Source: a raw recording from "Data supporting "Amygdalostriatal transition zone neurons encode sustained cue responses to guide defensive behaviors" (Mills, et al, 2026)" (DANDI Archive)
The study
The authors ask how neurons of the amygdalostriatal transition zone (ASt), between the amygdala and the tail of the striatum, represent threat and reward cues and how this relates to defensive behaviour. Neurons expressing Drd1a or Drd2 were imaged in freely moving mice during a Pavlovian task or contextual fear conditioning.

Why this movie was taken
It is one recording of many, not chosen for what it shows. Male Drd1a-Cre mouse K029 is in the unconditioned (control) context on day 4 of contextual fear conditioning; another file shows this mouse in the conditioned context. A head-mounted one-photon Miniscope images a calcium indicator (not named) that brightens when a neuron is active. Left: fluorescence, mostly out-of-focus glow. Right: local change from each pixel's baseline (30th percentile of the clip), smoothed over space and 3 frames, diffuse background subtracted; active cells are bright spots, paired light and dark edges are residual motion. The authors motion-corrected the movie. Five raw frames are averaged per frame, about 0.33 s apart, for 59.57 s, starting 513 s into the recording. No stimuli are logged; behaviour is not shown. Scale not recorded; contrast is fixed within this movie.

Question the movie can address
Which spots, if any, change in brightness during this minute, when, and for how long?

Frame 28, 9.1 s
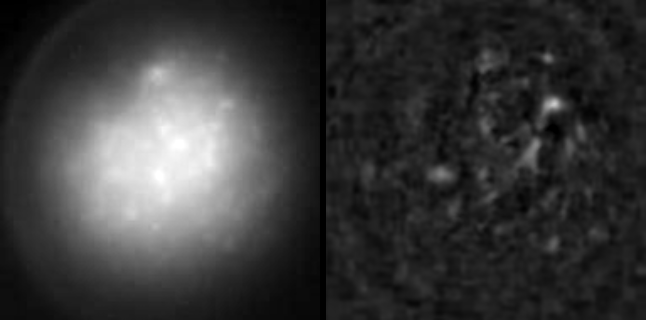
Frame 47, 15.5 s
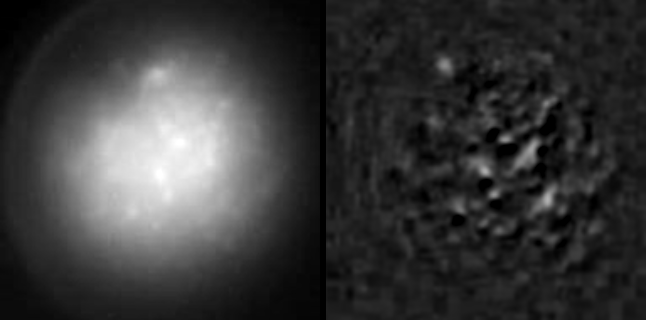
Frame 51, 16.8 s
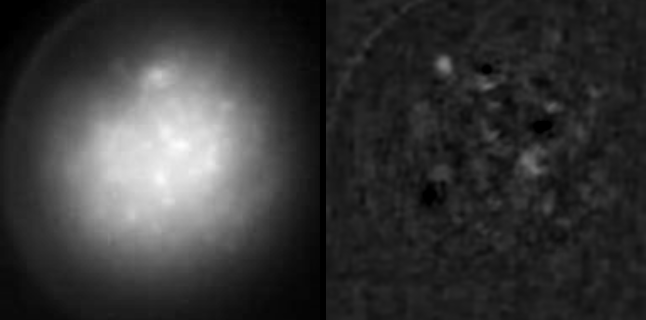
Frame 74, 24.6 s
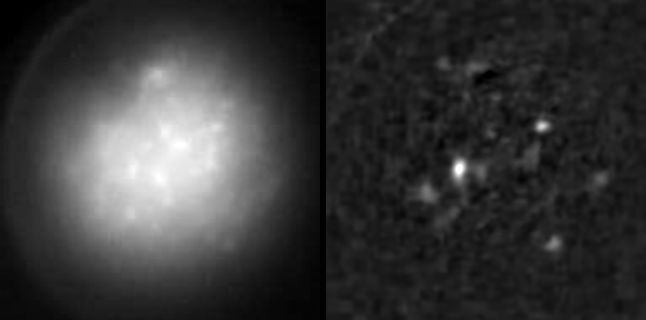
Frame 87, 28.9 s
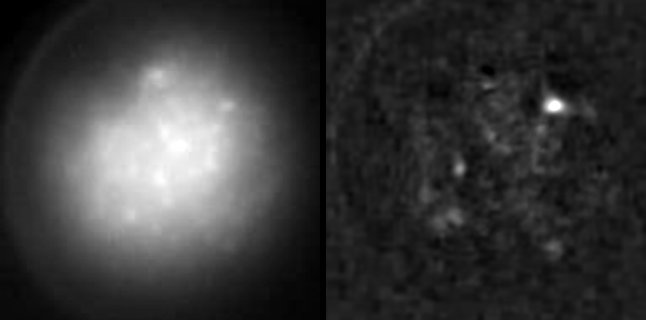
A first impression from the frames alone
A fixed dark phase of several seconds precedes firing, and the resting-baseline explanation does not fully account for it. The site is clearly dark at 16.8, 18.5, 20.2 and 21.9 s, including the two frames with least motion, and turns bright from about 23 s. The notes explain this as an often-active cell resting below its own raised baseline. That predicts darkness whenever the cell is silent, yet the site is near neutral around 9-13 s, at 32.3 s and at 45.8 s, and at most weakly dark at 50.5 s. A temporary dip below a more typical calcium level (a pause in ongoing firing, possibly inhibition) followed by renewed firing is therefore not excluded. A slow baseline step, focus change or vessel change would also fit.

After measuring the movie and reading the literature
A "dark" cell is probably just at rest
A spot that looks dark before it lights up is most likely a brain cell whose calcium glow has faded to its resting level after an earlier burst, and it looks dark because the picture subtracts a baseline taken while the cell was still partly glowing.

The test the first reader asked for, raw fluorescence through the whole recording, could not be run: only one minute is available. What follows concerns one cell and one dark phase, preceding 1 of its 3 large later events.

The dark patch is real and lies on the cell: the dark and bright centres agree within 1 px and the shapes correlate at 0.86. In the panel without baseline subtraction, site minus local ring, 16-23 s is the lowest stretch of the minute: 6.68 raw units against 7.1-7.8 in other quiet periods.

The time course suggests why. The cell was active as the clip began and faded smoothly for 22 s, its longest silence, until the next event near 23 s. The "neutral" periods the reader took as rest fall on shorter decays: 9-13 s is 8-12 s after a peak, and 32, 45 and 50-53 s follow events or small bumps. The strongest test uses only data after the dark phase: the later decays point to a resting floor of about 6.0-6.2 (upper limits 6.6-6.8), so at 6.69 the dark phase is not below rest. An exponential fitted to the first 12 s predicts 6.75.

Some measurements go the other way. Fitting to 15.8 s leaves the observed level 0.30 too low. The whole-minute model gives an extra dip of -0.05 with motion and focus terms but -0.20 without, and about -0.2 to -0.3 for the last four seconds. Moving the hand-placed event onsets widens the estimate to -0.44 to +0.26. A small real dip therefore remains possible; one as large as the 0.65-1.16 gap between the dark phase and the other 32-53 s quiet spells is not needed.

Excerpting and processing do produce the dark look. The baseline is each pixel's 30th percentile within this minute; two thirds of frames below it lie in 10-23 s, and the same level is 0.87 below the 30th percentile but level with the 5th. Five-frame averaging and three-frame smoothing span about a second and cannot create a phase of many seconds (inference).

Elsewhere, cell (217,126) in this movie also sinks to its floor before two events; the dip model agrees for one and is mixed for the other. Dark phases occur in 3 of 5 other movies, but these counts include motion edges and one probable halo, so they do not test the cause.

The source paper, searched by keyword, does not report this. The nearest opened work, PMC7815594, shows that below-baseline signals can be true inhibition; nothing here requires that. Whether the floor means spiking silence is untested.

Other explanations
Pause or inhibition below a more typical level (about 6%). For: lowest level of the minute; some model variants leave -0.2 to -0.3. Against: not below the floor estimated from later data alone; gradual decay with no downward step. A dip up to about 0.4 units, or loss of weak tonic firing throughout the gap, is not excluded.
Focus or tissue movement as main cause (about 4%). For: within 13-23 s the signal correlates with vertical shift (+0.59) and a focus proxy (-0.58); model results depend somewhat on these terms. Against: the terms change the dip by only about 0.15 units; the patch has the cell's shape and stays put through ±1 px shifts.
Bleaching or baseline drift (about 1%). Against: the ring falls 71.5 to 68.4, but site minus ring is higher late; a linear drift term leaves the dip at -0.05. A step was not modelled.
Vessel change (under 1%, inference). Against: cell-shaped, follows the cell's decay.
Halo of the upper neighbour (under 1%). Against: that source is brightest at 0-8 s, when the site is not dark, and the left-panel ring excluded it.

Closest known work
Nearest opened: PMC7815594 (passages), "Calcium Imaging and the Curse of Negativity": negative deviations can be real inhibition of tonically active neurons. Same: signal below baseline. Different: here the negative value is largely accounted for by a raised baseline.
PMC8032960 (opened, passages): choice of F0 method alters event interpretation, including some negative mean amplitudes. Different: event statistics of neurons and astrocytes, not a dark phase.
PMC11017743 (not opened; abstract): silencing spontaneous firing revealed the true calcium baseline in dorsal root ganglion.
PMC11057506 (not opened; abstract): striatal projection neurons are hyperpolarized at rest.
Left as new: nothing beyond a worked example of baseline choice.

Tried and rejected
Non-negative deconvolution with a free baseline ran to the grid edge (5.5); not used. Spot survey: darkness against fraction active gave rho -0.77, -0.64, -0.94 and -0.71 in four movies, +0.71 in 16123044, and was not computed in 16123054 (3 spots); motion-mixed, descriptive only. Gap against trough, 22 gaps, 20 hand-picked spots of which 8 gave no gap: rho -0.53, p=0.011, but pooled across cells and movies, gaps not independent, and this cell gave only one gap; not used as proof. Second cell (217,126): dip term -0.11 with and +0.02 without motion terms before its 17 s event, but -0.20 and -0.58 before the 54 s event, so it only partly supports the reading. Could not be run: the first reader's whole-recording plot (13,501 raw frames; only 890 are in the clip), and matching the cell to the conditioned-context session (not attempted).

